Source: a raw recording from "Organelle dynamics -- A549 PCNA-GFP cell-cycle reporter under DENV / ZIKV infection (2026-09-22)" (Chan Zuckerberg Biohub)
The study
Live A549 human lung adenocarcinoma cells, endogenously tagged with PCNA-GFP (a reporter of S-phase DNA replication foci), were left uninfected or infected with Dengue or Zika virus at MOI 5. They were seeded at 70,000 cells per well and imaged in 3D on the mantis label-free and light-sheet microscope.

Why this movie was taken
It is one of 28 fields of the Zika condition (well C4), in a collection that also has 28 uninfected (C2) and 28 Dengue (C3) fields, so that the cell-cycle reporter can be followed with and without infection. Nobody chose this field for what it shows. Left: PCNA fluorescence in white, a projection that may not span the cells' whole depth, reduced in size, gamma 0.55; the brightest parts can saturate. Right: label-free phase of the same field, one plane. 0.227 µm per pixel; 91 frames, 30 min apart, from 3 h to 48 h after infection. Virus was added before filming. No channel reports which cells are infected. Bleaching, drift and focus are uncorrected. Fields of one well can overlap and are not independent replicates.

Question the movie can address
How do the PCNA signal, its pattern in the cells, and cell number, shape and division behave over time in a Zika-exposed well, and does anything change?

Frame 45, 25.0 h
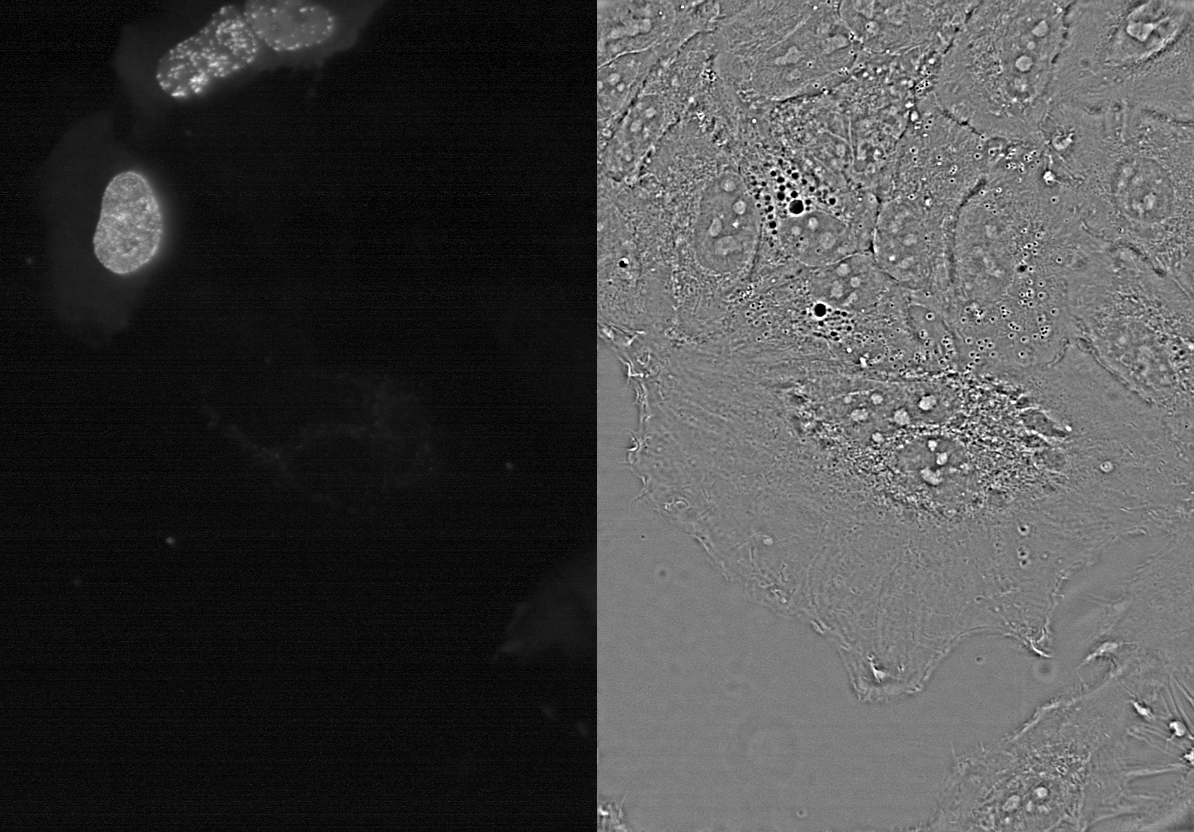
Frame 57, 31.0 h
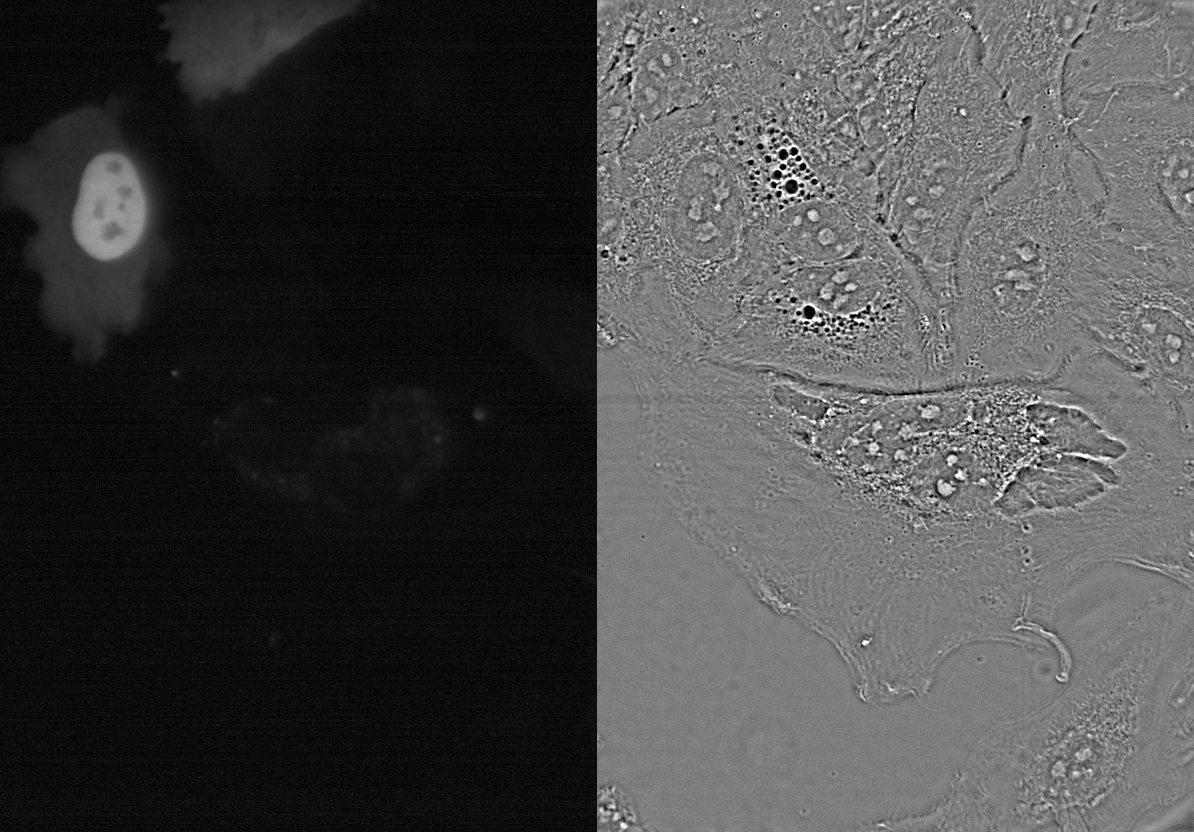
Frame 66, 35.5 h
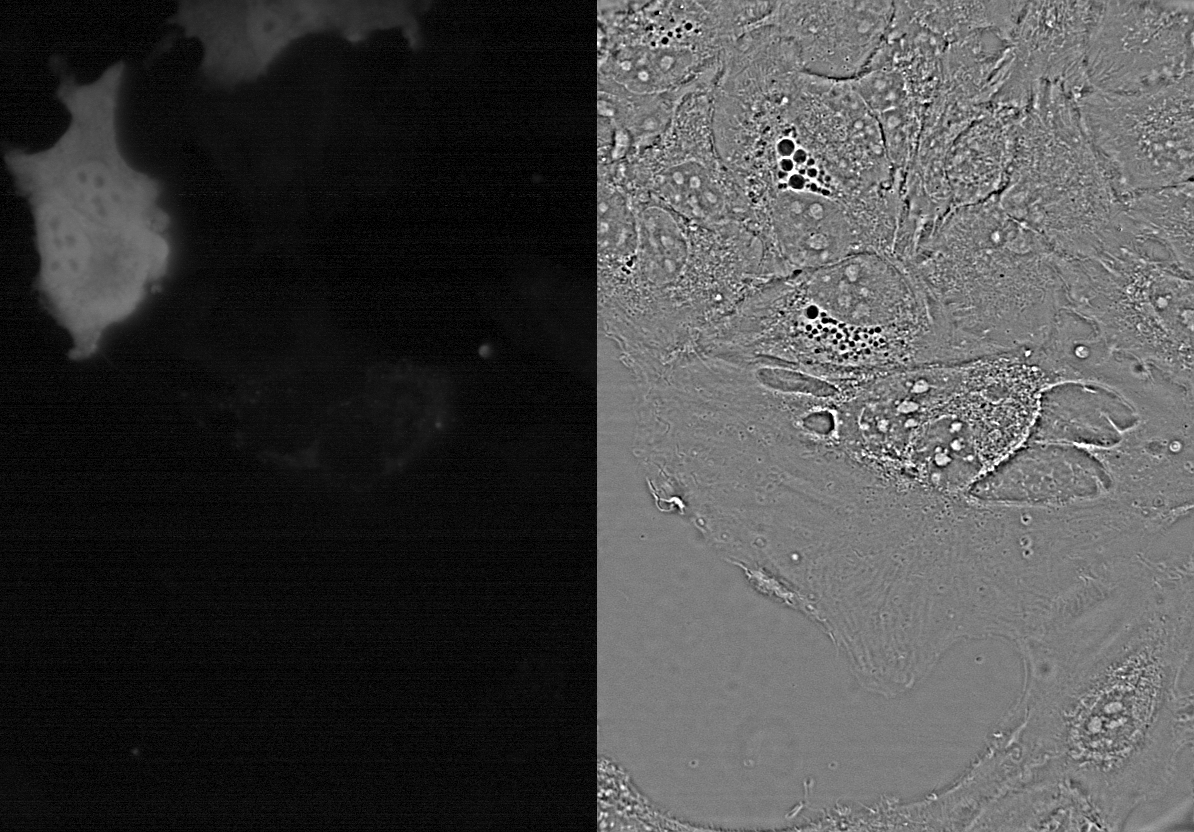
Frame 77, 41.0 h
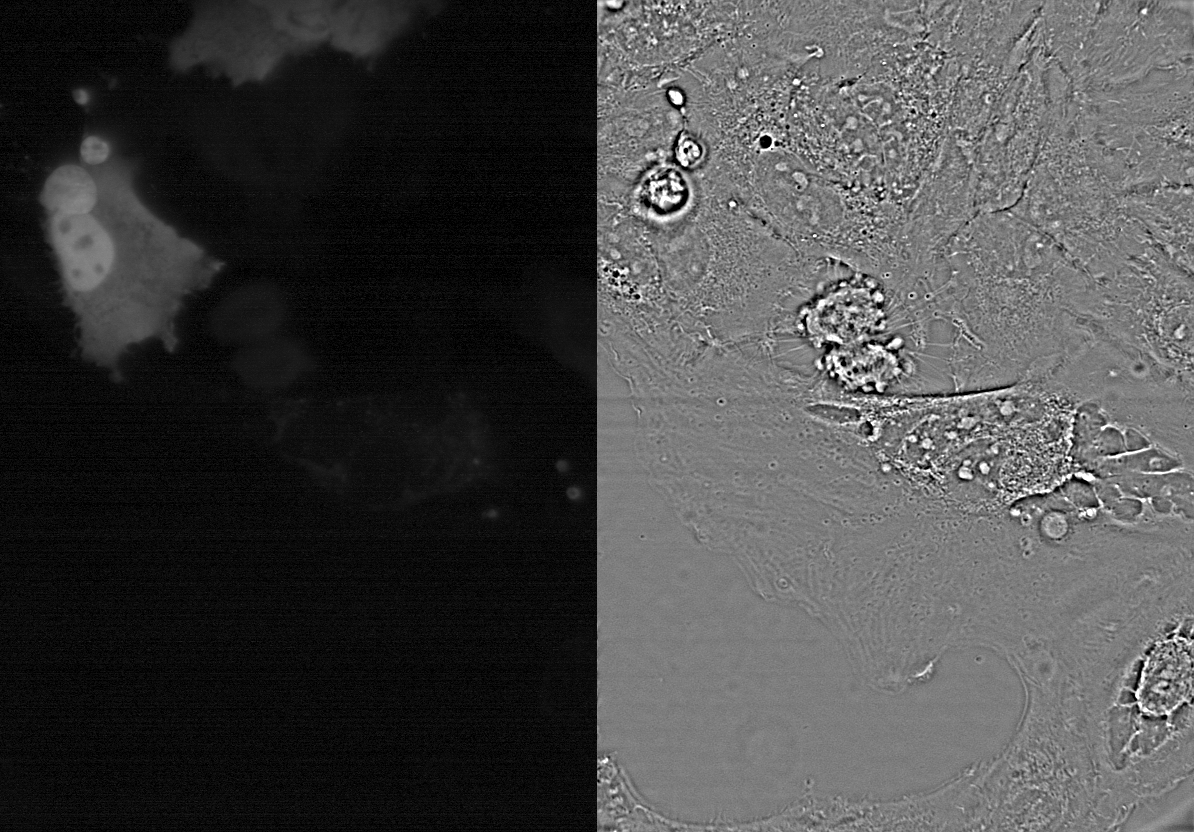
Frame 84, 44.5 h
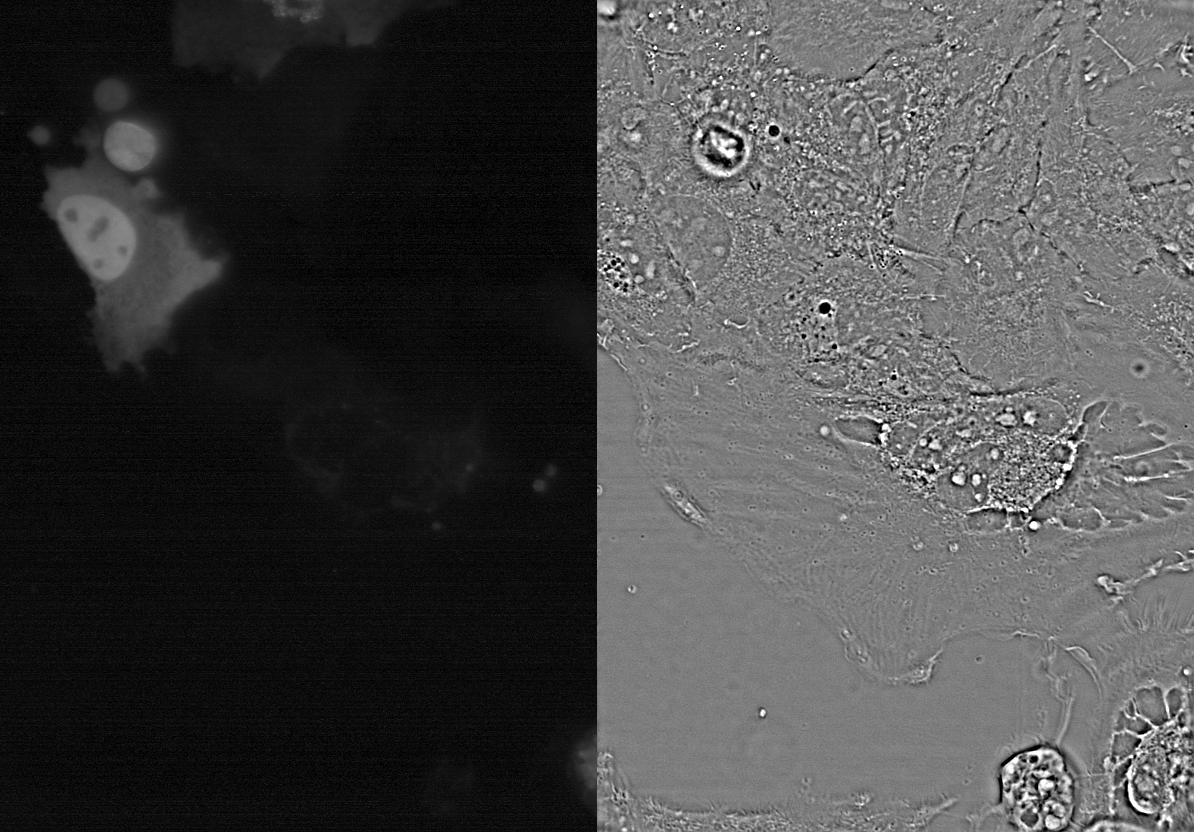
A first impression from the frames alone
Organelle zone draws together while smooth, strand-crossed clear spaces open around it, in two cells 15 h apart. In the large cell the granular zone around the nuclei becomes ragged at 24.5 h. Smooth bordered lobes are present at one end by 26 h and are crossed by strands later, and a small rounded one forms at the opposite end. The thin lamella stays spread to 48 h. The lower-right cell follows from about 39.5 h and is ringed by spoke-like strands by 44 h. The earlier notes record no such spaces in three uninfected fields. Inference, three readings: ER-derived vacuoles (described for Zika in other cells); organelles drawn inward, leaving cytoplasm emptied between strands; or a thick cell body retracting on fixed adhesions, even a second cell lying on the thin one, with retraction fibres as strands. The one-sided start and long survival do not fit ordinary apoptosis.

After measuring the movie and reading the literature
Clear, strand-crossed spaces open beside some cell bodies
At six places in three of four virus-exposed movies, and none seen in two uninfected movies sampled by eye, clear strand-crossed spaces opened beside lung cell bodies; whether they lie inside the cells or between them, and whether infection causes them, is untested.

What cannot be decided comes first. Whether these spaces lie inside a cell, pass through it or separate two cells needs the phase z-stack and membrane markers; a link to infection needs an infection marker and blind scoring of all fields. None could be run here.

What is seen: both cells named by the first reader develop clear spaces. In a large, spread, multinucleate cell the fuzzy organelle margin becomes notched at 24.5 h; the notches merge into bright-bordered lobes crossed by strands, present to 48 h. A second cell follows at 39-39.5 h and is ringed by spokes by 42.5-44.5 h. Contrast is steady in frames either side of the first onset and no frame repeats.

The title's "organelle zone draws together" is not confirmed in the large cell. Its organelle area does not fall, and later rises, though segmentation is imperfect; the edge retreats only 3-7 µm by an unstable measure. By eye the lobe tip moves outward, about 21 µm past the old edge, in this one cell, without correction for cell movement. The lobe also did not test as smoother than lamella.

Similar spaces occur at three sites in Zika field C4_0079 and one cluster in a Dengue field: six sites in three of four virus-exposed movies. None was seen in Zika field C4_0026 or two uninfected fields, on sampled frames. A detector failed its positive control. Fields of one well may overlap, and each condition is one well.

PCNA signal could not be read in the main movie's large cell. Of three readable sites elsewhere, two show dark holes with labelled cytoplasm beyond: 16-17 grey against 28-31 in C4_0079, and a weaker 33 against 45 in Dengue, where background is 11. At the third, the dark area follows a neighbour's edge. Three of six sites adjoin rounded or dying neighbours, and the Dengue cluster closed in about 4 h.

Spaces within or through one cell, and gaps between cells, are therefore level at about 40% each. The fluorescence is a projection and the phase one plane: neither created the spaces, but both can make a gap between overlapping cells look like a hole inside one.

Zika-induced vacuolization is known (PMC7508361, opened; Monel 2017 not opened). Only the peripheral, strand-crossed form in live cells might be new, and only if the spaces prove intracellular.

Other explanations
1. Gaps outside the cell, between a contracting body and adjacent or overlapping cells, with retraction fibres as strands: about 40%. For: dying neighbours at 3 of 6 sites; the Dengue cluster opened as a neighbour rounded and then closed; dark area along a neighbour's edge at 1 site; visible body compaction in the second cell. Against: no earlier cell edge and outward tip movement in the large cell; an underlying or overlying thin cell is not excluded.
2. Organelles drawn inward, leaving ordinary cytoplasm: about 15%. For: 3-7 µm edge retreat; compaction in the second cell. Against: no measurable loss of organelle area in the large cell; PCNA-dark holes at 2 other sites, which does not test the main movie.
3. Focus, reconstruction or display artefact: about 5%. One phase plane could show part of a taller structure as a closed space. Against: contrast SD 23.3-23.7 in every sixth frame across 9-30 h, including frames 43 and 49 either side of onset, and no repeated frames; holes in the separate fluorescence channel at 2 sites.
Zika-specificity: not supported, as 1 of 1 Dengue movie shows similar spaces. A general infection effect is untested; 0 of 2 controls is too few.

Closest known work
Nearest opened: PMC7508361 (passages): Zika in human primary myoblasts gives caspase-independent, paraptosis-like vacuolization with ER changes at 48 h. Same: virus, clear spaces, similar time. Differs: cell type, fixed EM; the passages read do not describe strand-crossed peripheral lobes or reversal. Left as possibly new: the live time course and peripheral, strand-crossed form, only if the spaces are intracellular. Not opened: PMC5470047 (Monel 2017, Zika massive vacuolization; the likely closest paper, known only from its citation in PMC7508361); PMC9555206 and PMC7697661 (vacuoles in Zika-infected neural progenitors; abstracts); PMC5490010 and PMC10959525 (transcellular tunnels in endothelial cells; abstracts; possible analogue for through-holes); PMC11166935 (label-free organelle dynamics in SARS-CoV-2; abstract).

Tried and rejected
Automatic detector for ridge-bounded smooth spaces: 0 in the main movie, where they are plain, so its zeros in controls count for nothing; its single hit, in C4_0026, was clustered vesicles or a dead cell by eye. Controls were therefore judged by eye on sampled frames. Phase mean grey (126 lobe, 125 elsewhere) is uninformative in a high-pass image; texture SD did not show the lobe as smoother. Main-cell PCNA: too faint and row-striped. Drift correction on the fixed mark: unstable in rows. Granular edge by texture: jumps with strands. Not run: z-stack, membrane/ER/infection markers, blind scoring of all 84 fields.

